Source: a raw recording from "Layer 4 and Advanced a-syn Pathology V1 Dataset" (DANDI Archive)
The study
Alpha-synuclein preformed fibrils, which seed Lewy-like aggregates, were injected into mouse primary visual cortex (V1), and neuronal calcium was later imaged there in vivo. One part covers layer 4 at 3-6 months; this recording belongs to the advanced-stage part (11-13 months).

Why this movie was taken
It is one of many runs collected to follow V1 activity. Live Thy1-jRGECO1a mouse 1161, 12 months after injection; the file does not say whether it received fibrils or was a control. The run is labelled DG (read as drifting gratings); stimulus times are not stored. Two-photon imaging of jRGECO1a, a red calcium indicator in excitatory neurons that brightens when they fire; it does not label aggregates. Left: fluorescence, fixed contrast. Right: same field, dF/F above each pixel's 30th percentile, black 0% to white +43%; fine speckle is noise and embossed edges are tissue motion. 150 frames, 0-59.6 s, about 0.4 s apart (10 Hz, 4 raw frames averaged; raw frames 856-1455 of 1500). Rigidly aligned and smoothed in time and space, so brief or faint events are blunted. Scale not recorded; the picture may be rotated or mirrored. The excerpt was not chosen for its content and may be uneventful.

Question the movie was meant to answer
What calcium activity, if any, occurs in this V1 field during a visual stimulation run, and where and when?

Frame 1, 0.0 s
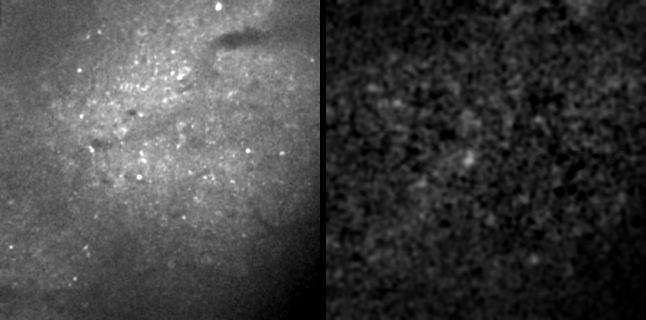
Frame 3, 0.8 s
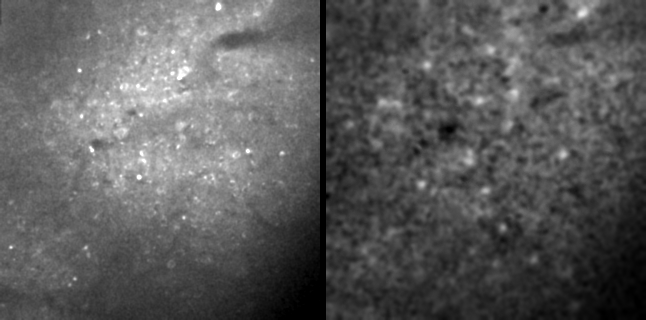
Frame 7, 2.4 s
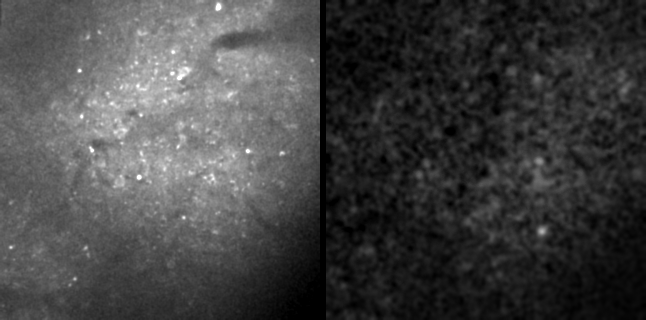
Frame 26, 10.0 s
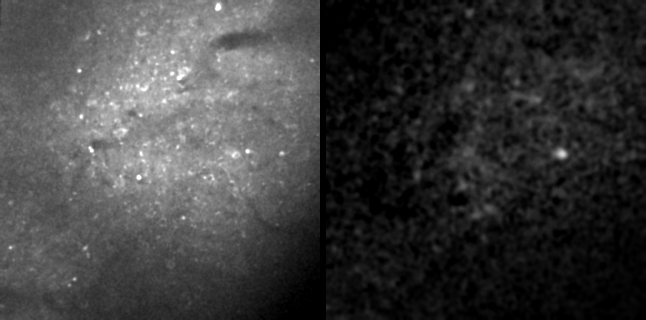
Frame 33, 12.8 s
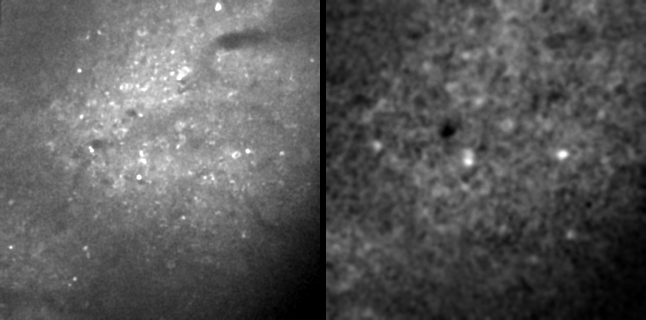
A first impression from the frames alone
Shared neuropil calcium rises recur about every 4 s, with uneven size and some slips in timing. Frames: the field alternates between almost no pixels above baseline (for example 6.8, 11.6, 15.2, 27.2, 38.8 and 50.8 s) and field-wide rises of about 10-26%. Peaks lie near 1, 5, 9, 13, 19.6, 24, 29.6, 33, 37.6, 40, 45.6, 48.4, 53 and 56 s. Known: gratings and arousal can both raise shared neuropil signal. Inference: a repeating stimulus could pace the rises, but their amplitude varies several-fold and the intervals are not exact (about 5.6 s before the largest rise), so an internal state probably gates the response or a behavioural rhythm contributes.

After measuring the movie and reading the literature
Whole-field brain glow often repeats every 4 seconds
In mouse visual cortex, the diffuse calcium signal across the picture shows a 4-second rhythm, clear in two grating runs of this mouse and weak in two other mice, but not seen in two spontaneous-run clips, so it is probably an ordinary response to a repeating stimulus mixed with larger unrelated fluctuations.

Is the field-wide brightening real, and what paces it? The decisive test, alignment to stimulus, pupil and running logs, cannot be run because none is stored. One available test also came out against a simple clock: the other grating runs predict a peak at 3.71 s of the 4 s cycle, and this clip peaks at 2.79 s (held-out p=0.35, 9 of 14 cycles positive).

The rises are real. The lit field brightens 4-21% at 16 peaks and 15 of 16 tiles follow it with r>=0.94. Frames 34 and 115 are bright everywhere; 12, 68, 99 and 129 are dark, partly from display clipping. It behaves like calcium: the surround rises about 20% while 148 static puncta keep a constant excess, unlike a laser change, and the 4 s part scales with local brightness, unlike monitor light. Lateral shifts are about 0.1 px. Axial motion and haemodynamics were not tested. Neuropil and out-of-focus cells cannot be separated.

The 4 s bin holds 29% of power, but as the largest peak at any period it is not significant in this clip and the first half alone prefers 5.65 s. Other runs help. Of three other grating movies, 1161 DG is strong (32%), 1229 is weak and 1218 is not significant alone. Those three share a phase (3.55, 3.89, 3.79 s), with joint p=0.00025; two spontaneous movies give p=0.90. Phase is stable between halves in 4 of 4 grating runs and 0 of 2 spontaneous ones, a pattern noticed afterwards. A 4% rhythm added to this mouse's spontaneous trace was detected, 2% was missed. A repeating stimulus is therefore likely (about 80%), with a start time that may differ between runs; that is inference.

Gating is not established. Two thirds of the variance is not locked, and its size (5.2% and 3.6% SD) resembles spontaneous activity (4.9%). Adding a constant response to it gives AR-null p=0.07-0.26 for gain spread. Near-zero cycles are 4 of 14 here and 1 of 14 in the second run. One cruder null favoured gating in this clip (p<0.001), not in the other (p=0.14). Random stimulus direction or contrast could also vary the size.

No source paper was found. The nearest opened paper, PMC5519560, already reports grating-driven, coherent neuropil; PMC6510533 reports additive ongoing activity. Treatment is unknown, so nothing bears on synuclein. This is an ordinary visual response in one clearly rhythmic mouse and two weakly rhythmic ones.

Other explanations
(1) Internal-state GATING (first reader): 4 of 14 cycles (29%) have near-zero gain here against 9-13% expected from addition; gain SD 0.83 against 0.60-0.72, p=0.07-0.26 in six AR models. The other 1161 DG run: 1 of 14 (7%), p=0.20-0.52. A null from shifted copies of the one spontaneous clip gave p<0.001 in this movie and p=0.14 in the other; I weigh it less because that clip is low at 0.25 Hz, but it is evidence for gating. Peak-to-peak spread is not larger than addition predicts (p=0.82). Not shown, not excluded; about 25%.
(2) Stimulus-dependent size (random direction, contrast or blanks): untestable without logs. No sign of a fixed order: two 1161 DG runs in absolute time r=-0.06, 8 shared cycles r=-0.43. May coexist with addition.
(3) Behavioural or arousal rhythm alone: this clip's failed held-out phase test would fit it. Against: same period and half-to-half phase stability in 4 of 4 grating runs, phase agreement of the other three, none in 2 spontaneous clips. About 14%. Arousal may supply the unlocked part; no pupil or running record.
(4) Artefact: uniform leak, gain and lateral motion contradicted. Axial motion and haemodynamics were not tested. About 6%.

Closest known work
NEAREST: PMC5519560 (opened): mouse V1 L2/3 neuropil is strongly driven by moving gratings, more reliably than cells, and its noise correlations are highly coherent across the field and depend on brain state. Same: field-wide grating-driven signal plus coherent variability. Differs: OGB/GCaMP6s, known 0.5-0.6 s stimuli with 1.5 s gaps, no fibril study. Left as new: only the same kind of signal in jRGECO1a mice of an aged fibril study, and a likely 4 s cycle for this dataset.
PMC6510533 (opened): ongoing activity adds to visual responses; an additive model explains up to 60% of trial-by-trial variance. Differs: widefield, bilateral, task.
PMC6181368 (opened): Thy1-jRGECO1a V1 cells respond to eight-direction gratings; anaesthetised, single cells, neuropil corrected.
PMC8643497 (opened): cortical calcium imaging nine months after striatal alpha-synuclein seeding; GCaMP6s; in the passages found neuropil is only a correction and no grating test appears.
PMC5883328 and PMC5105162 (not opened; abstracts): arousal affects V1; pupil tracks cortical state.

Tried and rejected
Rejected causes: uniform light leak, laser or gain fluctuation, lateral motion and repeated frames, a fixed stimulus order with matched sizes. Rejected claim: one shared phase for all four grating runs (a check p=0.083; a check held-out p=0.35 for this movie).
Processing: averaging 4 frames and 1-2-1 smoothing blunt peaks and cannot by themselves make a narrow 4 s line in some runs only. Raw 2.25 or 2.75 Hz rhythms (breathing, for example) would alias to 4 s at 10-12% of their size, so a locked part of about 5% would need a raw swing above 40%; this is unlikely but raw frames were not available. The 60 s excerpt is exactly 15 cycles of 4 s, which sharpens that bin, and it covers 40% of the run; shorter windows prefer 4.0-4.05 s in 3 of 4 cuts of this clip and 5.65 s in the first half. Intensities were rebuilt from 8-bit panels, so the dimmest areas are clipped. Axial motion and haemodynamics were not tested.

